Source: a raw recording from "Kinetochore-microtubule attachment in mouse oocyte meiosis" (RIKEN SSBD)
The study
The authors ask how the stability of kinetochore-microtubule attachments is regulated in space and time during meiosis I in mouse oocytes, considering Aurora B/C kinase, PP2A-B56 phosphatase and bivalent stretching.

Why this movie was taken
It is one of a set of live oocyte recordings comparing mNeonGreen-Nsl1, PP2A-B56ε-mNeonGreen and PP2A-B56ε-mNeonGreen-Nsl1. Presumably the last fusion is meant to place the phosphatase at kinetochores through Nsl1. Which construct this oocyte expressed is not recorded; the file name lists two of them. Nobody selected this recording for what it shows. Left panel: confocal fluorescence, maximum projection of 17 planes 1.5 µm apart; green is the fusion, magenta is H2B-mCherry (chromosomes). Right panel: transmitted light, middle plane only. 0.068 µm per pixel, field 30 µm. 90 frames, about 10 min apart, 0 to 891.7 min; the stage at time zero is not recorded. The projection loses depth. Images are smoothed, gamma 0.8, with fixed contrast per channel for this movie; a weak channel may show mostly background. Bleaching is uncorrected. Whole-field jumps are probably the microscope re-centring on the chromosomes.

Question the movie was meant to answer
Where is the green fusion during meiosis, and how do the chromosomes behave in an oocyte expressing it?

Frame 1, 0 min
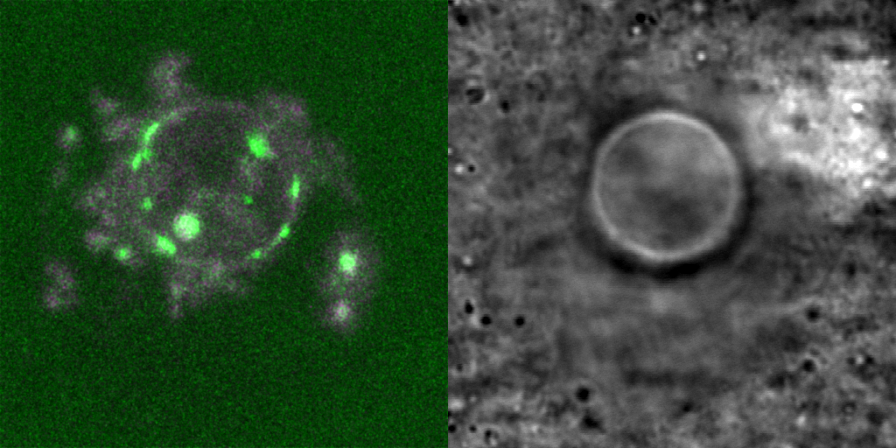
The system is a mouse oocyte nucleus at the start of meiosis I. It holds 20 bivalents, pairs of homologous chromosomes joined by crossovers. Normally the nuclear envelope breaks down, a spindle assembles without centrioles, and each bivalent is pulled into tension between homologous kinetochores before the homologues separate. Aurora B/C destabilises faulty attachments and PP2A-B56 opposes it. Nsl1, part of the Mis12 complex, sits at kinetochores, so a phosphatase fused to it could shift that balance; this oocyte's construct is unknown.

The oocyte is still in prophase I, or at the very threshold of leaving it. The smooth sphere, about 10 µm across, is its compact nucleolus, which normally disassembles around envelope breakdown. Even material surrounds it and granular cytoplasm lies beyond, so the nucleus is probably intact, although the envelope itself is not clearly resolved. H2B-mCherry marks chromatin ringing the nucleolus, with further clumps outside, as in the surrounded-nucleolus state of fully grown oocytes. The fusion is concentrated in patches on that rim and in a few detached chromatin bodies. These are probably clustered centromeres, since mouse centromeres lie near chromosome ends and gather at the nucleolus. That fits an Nsl1-containing fusion but does not prove one.

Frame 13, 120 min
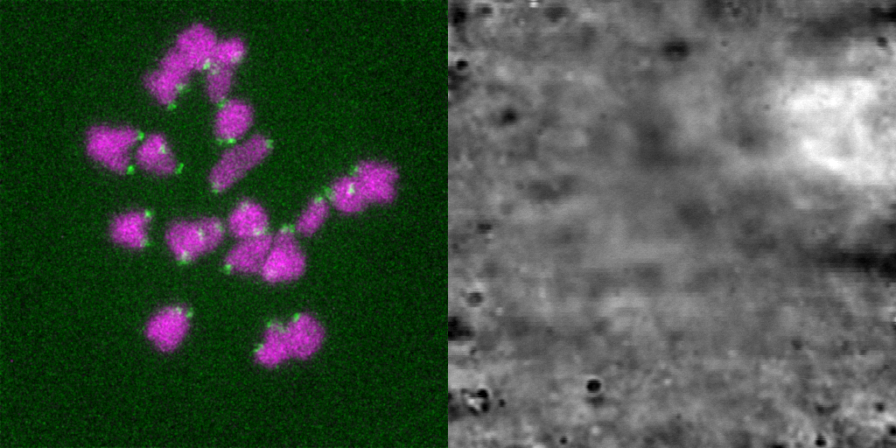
The oocyte has entered meiosis I, and its bivalents have condensed, individualised and begun to scatter. The nucleus was intact at 20 min, its envelope clear in transmitted light. By 40 min both envelope and nucleolus are gone and chromatin has collapsed into a tangled mass with projecting arms, so breakdown took at most 20 min. Cdk1 activation normally drives this. H2B-mCherry brightens sharply, probably through compaction plus some added loading. By 80 min the mass has resolved into compact bodies, close to the expected twenty.

The fusion's large patches have become small puncta, often paired, at bivalent ends, as expected when clustered centromeres disperse into individual kinetochores. Nsl1 would sit there, but PP2A-B56 can too, so the construct remains open.

About 80–100 min after breakdown, no plate has formed. Most bivalents are still compact, several with their puncta on one side; one is elongated with puncta at opposite ends, perhaps early stretching. Microtubules are unlabelled, and this stage is often disordered in normal oocytes, so it does not indicate failure.

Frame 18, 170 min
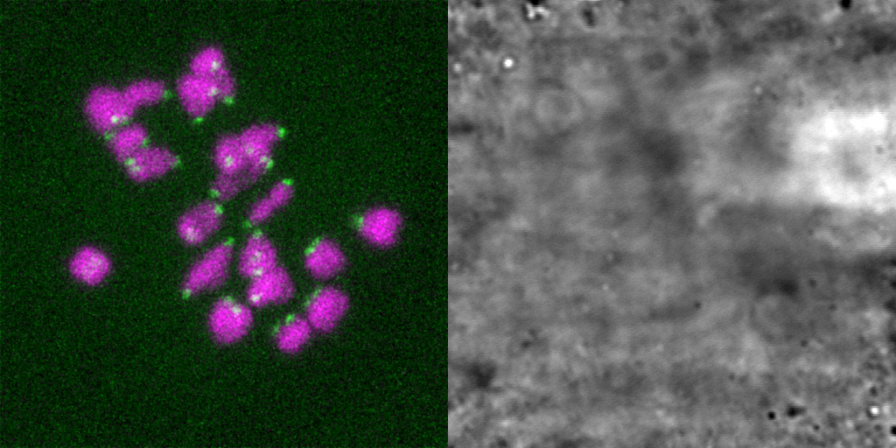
The oocyte is in prometaphase I, and a few bivalents appear to be coming under tension between opposite poles. The elongated bivalent noted at 120 min stays stretched, with fusion puncta at its two ends, through at least 150 min, which supports the early-stretching reading. By 170 min several bivalents near the middle are elongated along roughly the same direction. Shared orientation suggests that a common spindle axis is forming, with microtubules pulling homologous kinetochores apart while crossovers hold them together; the spindle itself is unlabelled.

The bivalents rearranged from scattered groups and an arc, most visibly after 150 min, into a loose band roughly across that axis, with one outlier on each side. Several peripheral bivalents remain compact, their puncta facing the interior. In other mouse oocytes, bivalents form such a prometaphase belt, arms outward, before biorienting. Kinetochore puncta persist without an obvious change in brightness, so they still do not identify the construct.

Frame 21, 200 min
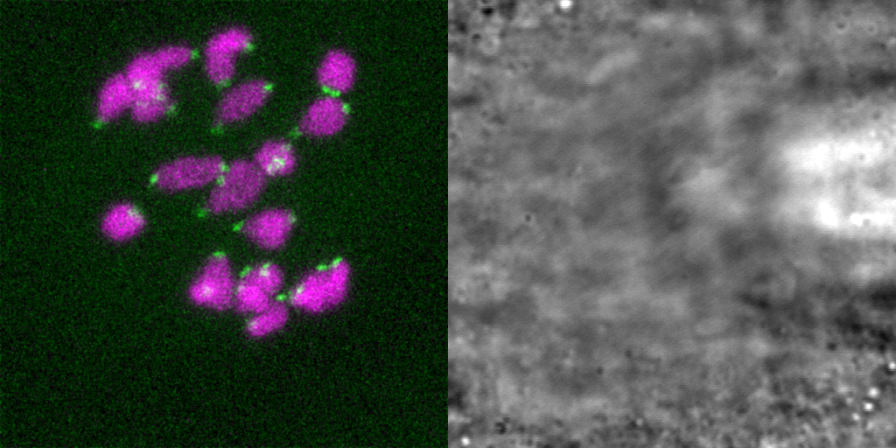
The oocyte is still in prometaphase I, with more bivalents apparently coming under bipolar tension but no metaphase plate forming. By 200 min several bivalents in the centre and upper half are elongated or tapered, with fusion puncta at opposite ends. Their long axes run in broadly similar directions, which supports the emerging spindle axis. Microtubules are probably pulling homologous kinetochores apart.

Attachment still looks changeable. A thin bivalent is stretched most at 190 min, but at 200 min a rounded body with clustered puncta lies near its place. If this is the same bivalent, it either released its tension, as when faulty attachments are corrected, or turned end-on in the projection; 10-min sampling cannot decide.

The earlier loose band has not tightened, and gaps have opened between groups. One outlier has probably joined the lower group, whereas the other remains compact, its puncta facing the interior, consistent with not yet being bioriented. The fusion stays at kinetochores throughout.

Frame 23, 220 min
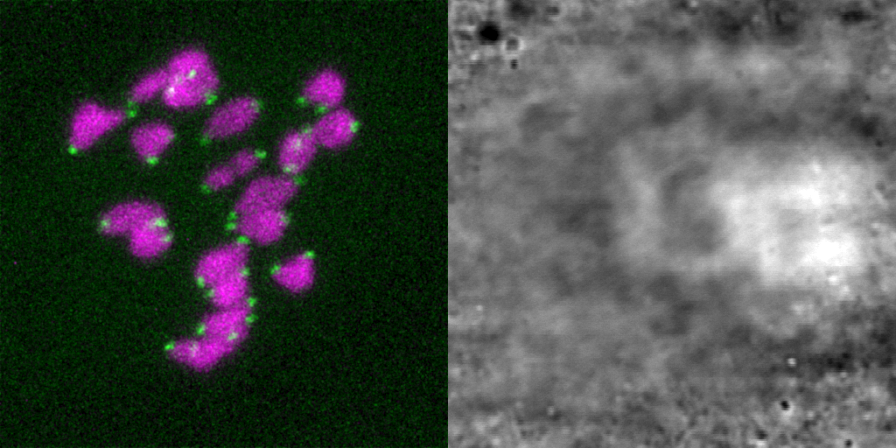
The oocyte remains in prometaphase I, still sorting out its attachments about 3 h after envelope breakdown. A thin bivalent is again plainly stretched near the centre at 210 and 220 min, its two lobes joined by a narrow waist and fusion puncta at the outer ends. The lobes are probably homologues pulled toward opposite poles and held by a crossover. If this is the thin bivalent of 190 min, the rounded body at 200 min may have been a different one, now apparently beside the group to its right, which weakens the tension-release reading.

Tension looks steady in the neighbouring stretched bivalent, which keeps its shape and orientation throughout. The compact outlier has moved up against an elongated bivalent, suggesting it has been drawn inward. The lower bivalents have gathered into a curved chain, while the upper cluster has opened up. Several compact bivalents still carry puncta on one side or at oblique angles, so biorientation appears incomplete and no plate has formed.

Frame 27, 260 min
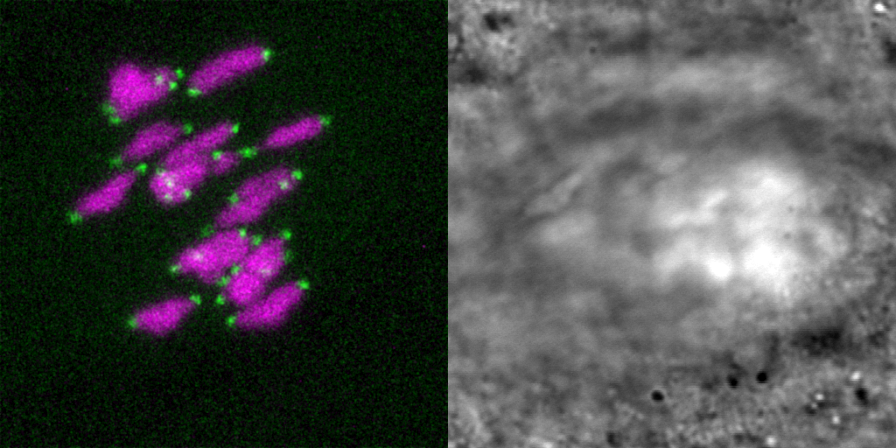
The oocyte is in prometaphase I, and most bivalents now appear bioriented, their homologous kinetochores pulled toward opposite poles. Elongated bivalents were a minority at 220 min. By 240 min several more had stretched, and by 250–260 min most are spindle-shaped, nearly parallel, with fusion puncta at opposite ends. In transmitted light, faint streaks running roughly along their axes supply independent, though indirect, evidence of a spindle.

The switch looks quick for individual bivalents. At 240 min three compact bodies at the edge of the group still had their puncta on one side or over their faces; by 250 min stretched bivalents lie near those places, probably the same ones after reorienting. Tension then largely persists, as expected if stretching moves kinetochores away from Aurora B/C and stabilises attachments.

Alignment lags behind: bivalents remain staggered along the axis rather than in a tight plate, and a rounded body near the middle still has puncta over its face, either unstretched or end-on.

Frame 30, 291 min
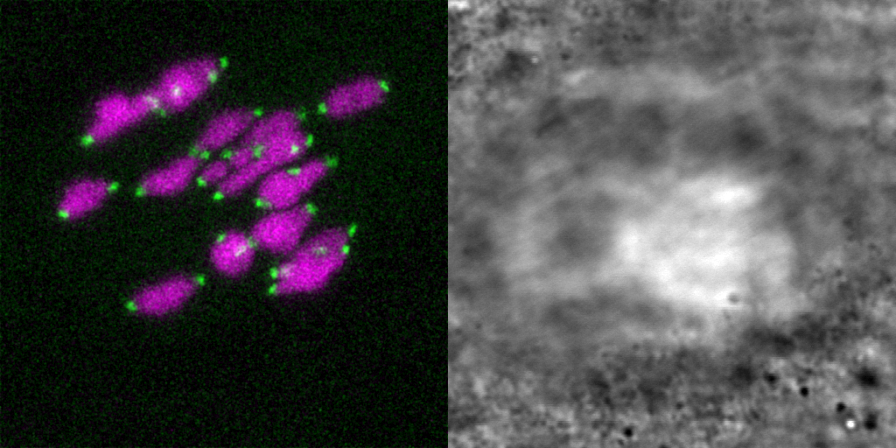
The oocyte remains in prometaphase I about 4 h after envelope breakdown, with most bivalents under apparent bipolar tension yet still not aligned. They keep nearly parallel axes, with fusion puncta at opposite ends, so the spindle axis looks stable, but they have spread along it rather than tightened. One stretched bivalent shifted outward between 271 and 291 min and now lies apart toward one pole, while others sit toward the opposite side. Biorientation alone is therefore not centring them; spindle elongation or unbalanced poleward pull may contribute.

Not every attachment looks settled. A rounded body beside the lower group still has puncta over its face and probably persists from 260 min, consistent with an unstretched or end-on bivalent. Another rounded body at 271 min probably became the bivalent stretched nearby by 291 min, although rotation and overlap make its identity uncertain.

The fusion stays at kinetochores. Incomplete alignment can still be normal at this stage, so it says nothing firm about phosphatase activity.

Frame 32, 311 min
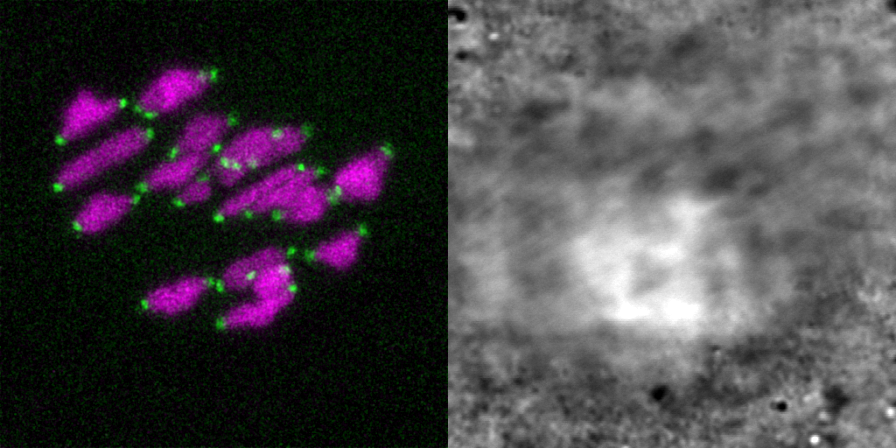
The oocyte is still in prometaphase I, about 4.5 h after envelope breakdown, and its bivalents are shifting along the spindle axis without forming a plate. The bivalent that stood apart toward one pole at 291 min lay against the central group by 301 min, so it was probably drawn back in while still stretched. Meanwhile, others moved outward: by 311 min two lie toward that pole, several toward the opposite one, and a gap separates the lower group. Bipolar tension therefore coexists with unstable position, probably because poleward and centring forces remain unbalanced.

Most bivalents keep nearly parallel axes and fusion puncta at both ends, so this spreading is not homologue separation. The rounded body was still compact at 301 min, with puncta over its face. By 311 min it is no longer distinguishable; it may have stretched or become hidden among the overlapping lower bivalents. Kinetochore labelling persists without a clear change, so it still does not identify the construct.

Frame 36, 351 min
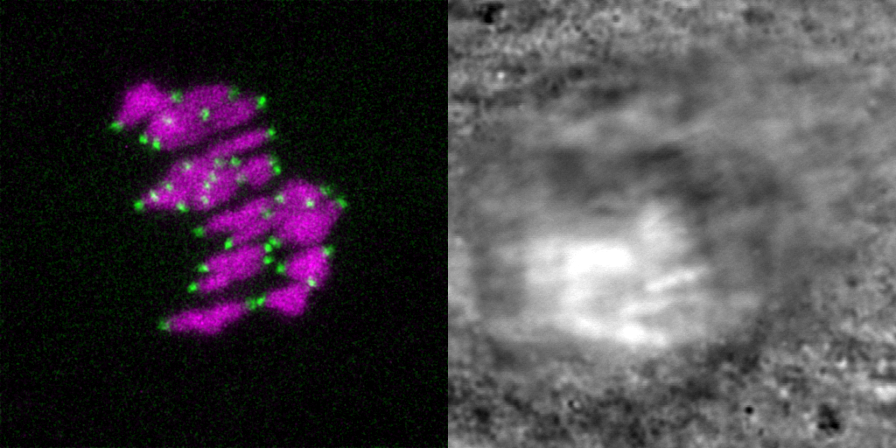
The oocyte is now congressing its bivalents, gathering them toward the spindle middle about 5.3 h after envelope breakdown. They stayed widely spread along the axis through 331 min, then closed up from both sides. By 341 min the group nearest one pole had begun moving in, and by 351 min most bivalents form a curved band roughly across the axis, still staggered and more than one bivalent deep, so short of a tight metaphase plate.

They moved inward while elongated and nearly parallel, with fusion puncta at opposite ends, so centring did not require most bivalents to lose bipolar tension. Antagonistic kinetochore pulling plus outward pushing on chromosome arms probably drives this; in other cells, chromokinesins contribute to such pushing.

The rounded body lost from view at 311 min was probably hidden: a rounded bivalent stands alone in the lower group at 321 min, puncta on opposite sides, suggesting biorientation with little stretch or a tilt in depth. The fusion remains at kinetochores.

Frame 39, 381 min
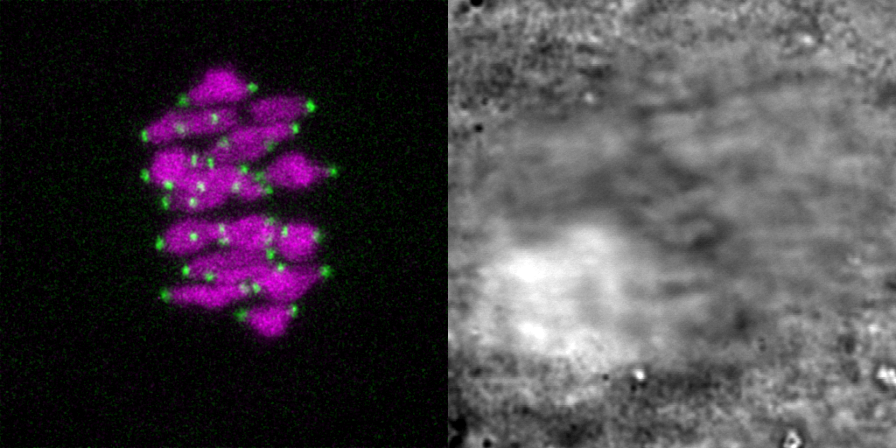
The oocyte remains in late prometaphase I, almost 6 h after envelope breakdown: its bivalents are evening into a straighter band but not yet a single-layered plate. The curved band of 351 min straightened by 371–381 min. Over the same period, mostly after 361 min, the shared bivalent axis turned by roughly 15° while the bivalents stayed nearly parallel. They probably turned with the spindle as a unit, although rotation of the whole oocyte is possible. Many fusion puncta still lie inside the band, because bivalents remain two or three deep along the axis.

Biorientation is holding during this slow alignment. A rounded bivalent on one polar side has puncta at opposite ends, and by 381 min its outer end is drawn into a narrow tip, suggesting strong poleward pull despite its off-centre position. The bivalents at the two edges of the band hold both kinetochores toward the interior while their chromatin bulges outward, consistent with arms being pushed off the spindle. Kinetochore labelling shows no clear change.

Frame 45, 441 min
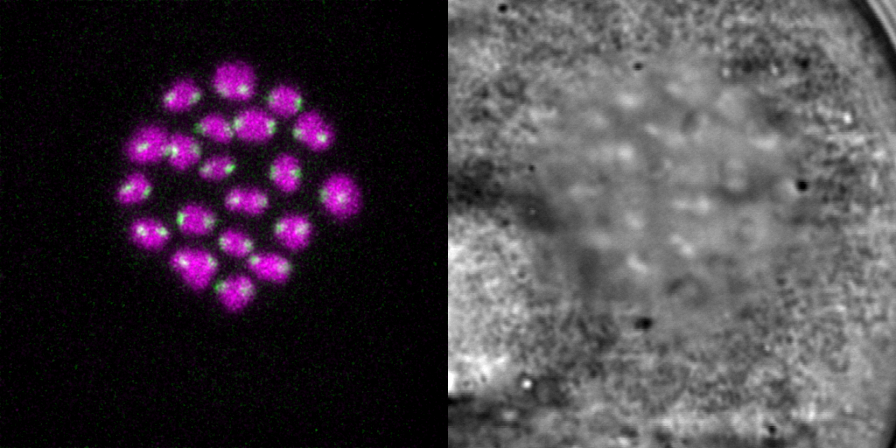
The oocyte's bivalents appear to have stayed bioriented while the spindle swung from side-on toward end-on. From about 411 min they all shorten together, and by 441 min they form a round field about 16 µm across. Paired fusion puncta lie close together over the chromatin, mostly offset in one direction, as expected if some tilt remains. In transmitted light, the streaks along the axis give way to round spots, which also suggests a view down the spindle. Simultaneous loss of tension could round the bivalents too, but would not readily produce this ordered field. Whether the spindle turned inside the oocyte or the whole cell rolled is unclear.

This view resolves 20 bodies, the full set of bivalents, so homologues have probably not separated about 6.8 h after breakdown. Alignment was still imperfect before the turn: bivalents jutted toward both poles at 411 min. Stagger along the axis is now hidden in depth, so the tidy array does not show a completed plate.

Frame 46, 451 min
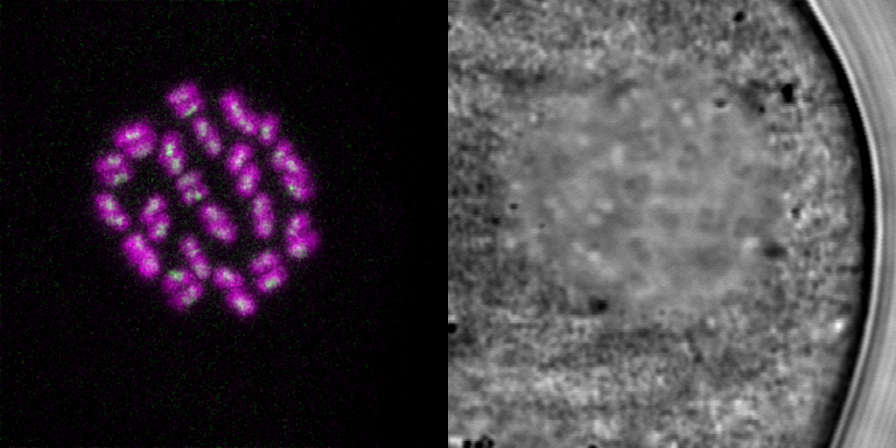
The oocyte has probably just begun anaphase I, letting its homologues go while the spindle is still seen roughly end-on. At 441 min each bivalent was one rounded mass with fusion puncta mostly at opposite edges. By 451 min about 20 two-lobed bodies fill a similar round field, several with a clear cleft between lobes, and most lobes carry fusion signal near their own middle, often as a short bar or doublet. That fits pairs of homologues moving apart in depth, each seen along its kinetochore-to-arm axis, with sister kinetochores perhaps resolved. Normally separase cuts arm cohesin to release them.

The lobes are offset in a broadly common direction, as expected for two sets viewed at a tilt. That direction differs from 441 min, so the spindle or oocyte also turned, and rotation of intact bivalents remains possible. The fusion stays at kinetochores, though its puncta look somewhat weaker and less compact.

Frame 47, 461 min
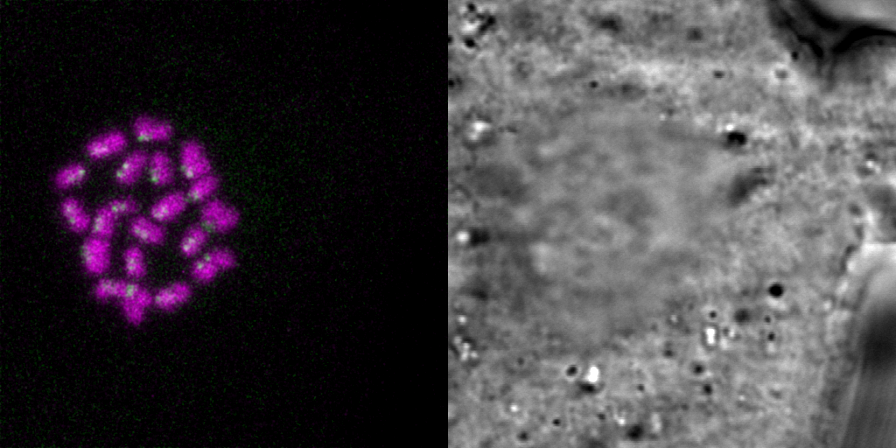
The oocyte is now in anaphase I, and the homologues look fully parted: the paired lobes of 451 min have given way to about 20 mostly single bodies, with fusion signal usually a close doublet near one end or side. Each body is probably one homologue whose sister kinetochores stay together, as expected if centromeric cohesin is protected while arm cohesin is cleaved. Bivalents merely rotated would be expected to carry well-separated puncta on opposite sides, so the anaphase reading strengthens.

Only one set is recognisable. Its partners have probably moved out of the imaged depth, perhaps helped by re-centring on this set. Many peripheral chromosomes hold their kinetochores toward the interior, arms outward, and the field is slightly narrower, consistent with kinetochores being drawn toward a pole.

The fusion is also leaving kinetochores: their signal has fallen by about 40% on the displayed scale since 441 min, while H2B-mCherry on the same chromosomes has dimmed much less, so depth or bleaching alone is unlikely. Falling Cdk1 and Aurora activity probably loosens outer kinetochores; in HeLa cells the Mis12-complex subunit Dsn1 also declines there in anaphase (PMC8595645). The oocyte surface looks different nearby, but polar body formation cannot be judged.

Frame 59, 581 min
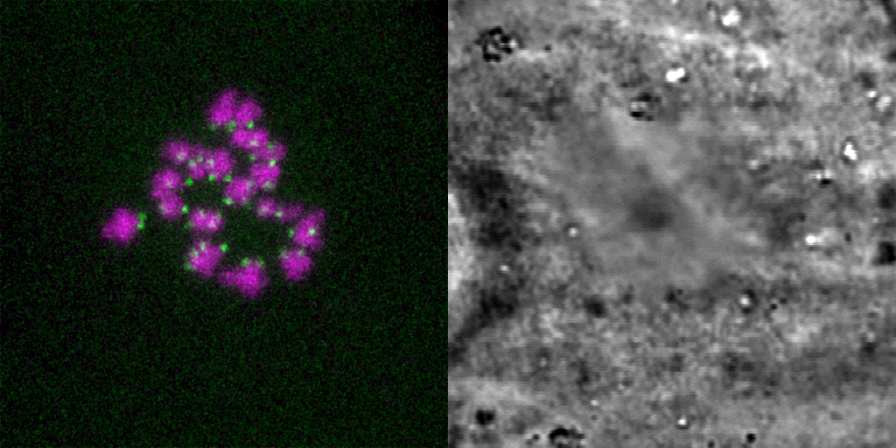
The oocyte has finished separating its homologues and passed into meiosis II, where a new spindle is probably sorting single chromosomes. From 471 to 521 min the retained set packed into one dense mass about 10 µm across, as in telophase I. It appeared as a narrow bar at 541 min, through rearrangement or an edge-on turn, then quickly loosened toward individual bodies by 561 min. No nucleus or nucleolus re-formed, fitting the usual direct passage between divisions as Cdk1 activity recovers.

Kinetochores lost most of their fusion signal and then reloaded it. The signal reached its minimum at 471–501 min, about a third of the 441 min level, and rose sharply between 511 and 531 min while the mass was still compact. H2B-mCherry changed little, so this is probably disassembly and reassembly of outer kinetochores. A compact fusion body without H2B-mCherry appeared about 14 µm from the mass at 481–491 min. It could be a spindle-midzone remnant: in a sibling oocyte the fusion gathers between the parting sets just after anaphase. An aggregate remains possible, and polar body extrusion is unconfirmed.

By 581 min roughly 20 chromosomes form a loose array, most with paired puncta on one side, probably sister kinetochores held by protected centromeric cohesin. Many face the interior, where a granule-poor zone with faint streaks suggests a spindle; one outlying chromosome points its pair inward too. Diffuse cytoplasmic fusion signal has begun rising since about 551 min.

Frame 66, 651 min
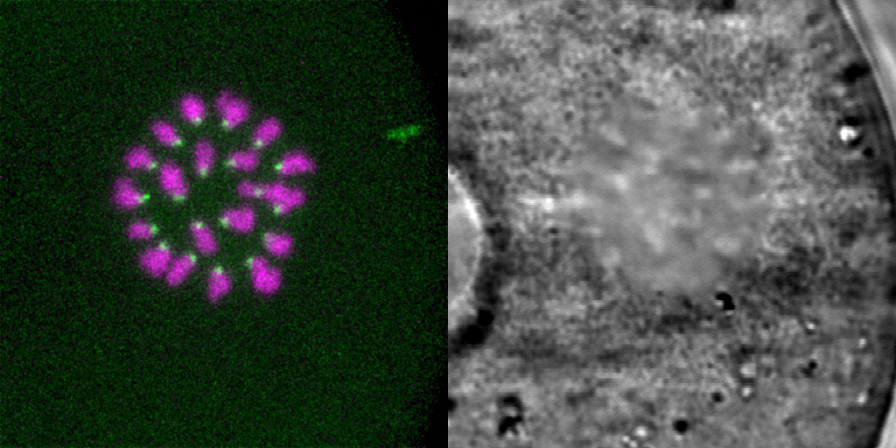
The oocyte is in meiosis II, gathering its chromosomes into an ordered ring-like array on the new spindle. The outlying chromosome stayed apart through 601 min, its kinetochores facing the group, and lay at the array's edge by 611 min, probably carried in along spindle microtubules. The array then became rounder and more regular, most clearly from 631 to 641 min.

At 651 min about 20 separate bodies are resolved, a full haploid set, which strongly supports completed homologue separation. Nearly all hold their fusion-marked kinetochores inward and their chromatin outward, consistent with microtubules holding centromeres while arms are pushed off the spindle. The granule-poor zone changed from lengthwise streaks to a round, mottled patch, so this is probably a view down the spindle; alignment in depth, and thus a true metaphase II plate, remains unproven.

A fusion-channel streak without H2B-mCherry has come into view near the oocyte surface since 631 min, beside a refractile granule at 651 min. It is not kinetochores; a midbody remnant left by the first division, an aggregate or an autofluorescent body would all fit. No polar body is identifiable.

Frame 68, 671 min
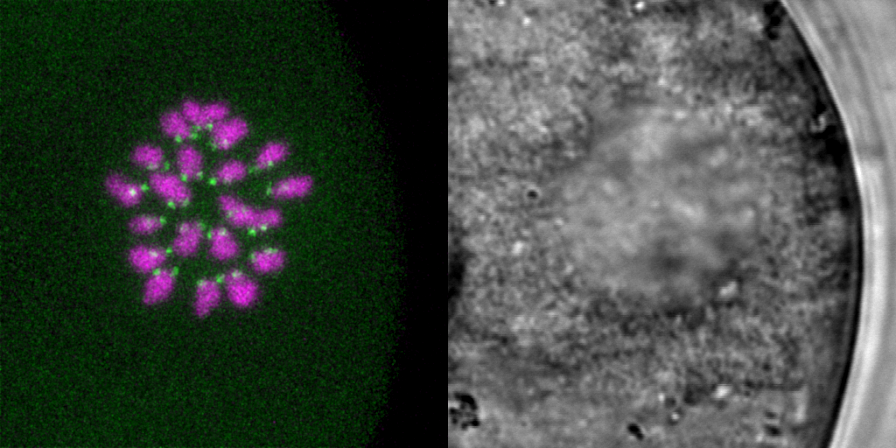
The oocyte is holding its chromosomes in the ring-like meiosis II array, with little sign of a change in tension. About 20 bodies remain, mostly with the same neighbours, so sister chromatids have not separated. At 671 min many fusion puncta are resolved as spaced pairs lying just inside the chromatin, as expected for sister kinetochores facing a spindle. They are clearer than at 651 min, when the puncta were dimmer, but their spacing, just under 1 µm, is about what it was at 581–631 min. The clearer pairs therefore probably reflect a small turn or a change of focus rather than sisters being pulled harder apart.

Chromosomes still shift within the array: two at its upper edge drew together by 661 min, and four are bunched there by 671 min, leaving gaps beside them.

Lengthwise streaks returned briefly at 661 min while the array kept its ring layout, so the streak-to-mottle change noted at 651 min is weak evidence for spindle orientation; it probably depends partly on focal depth. The fusion-channel streak near the surface shrank and vanished, as surface granules also changed, so it probably left the imaged depth. Kinetochore labelling persists.

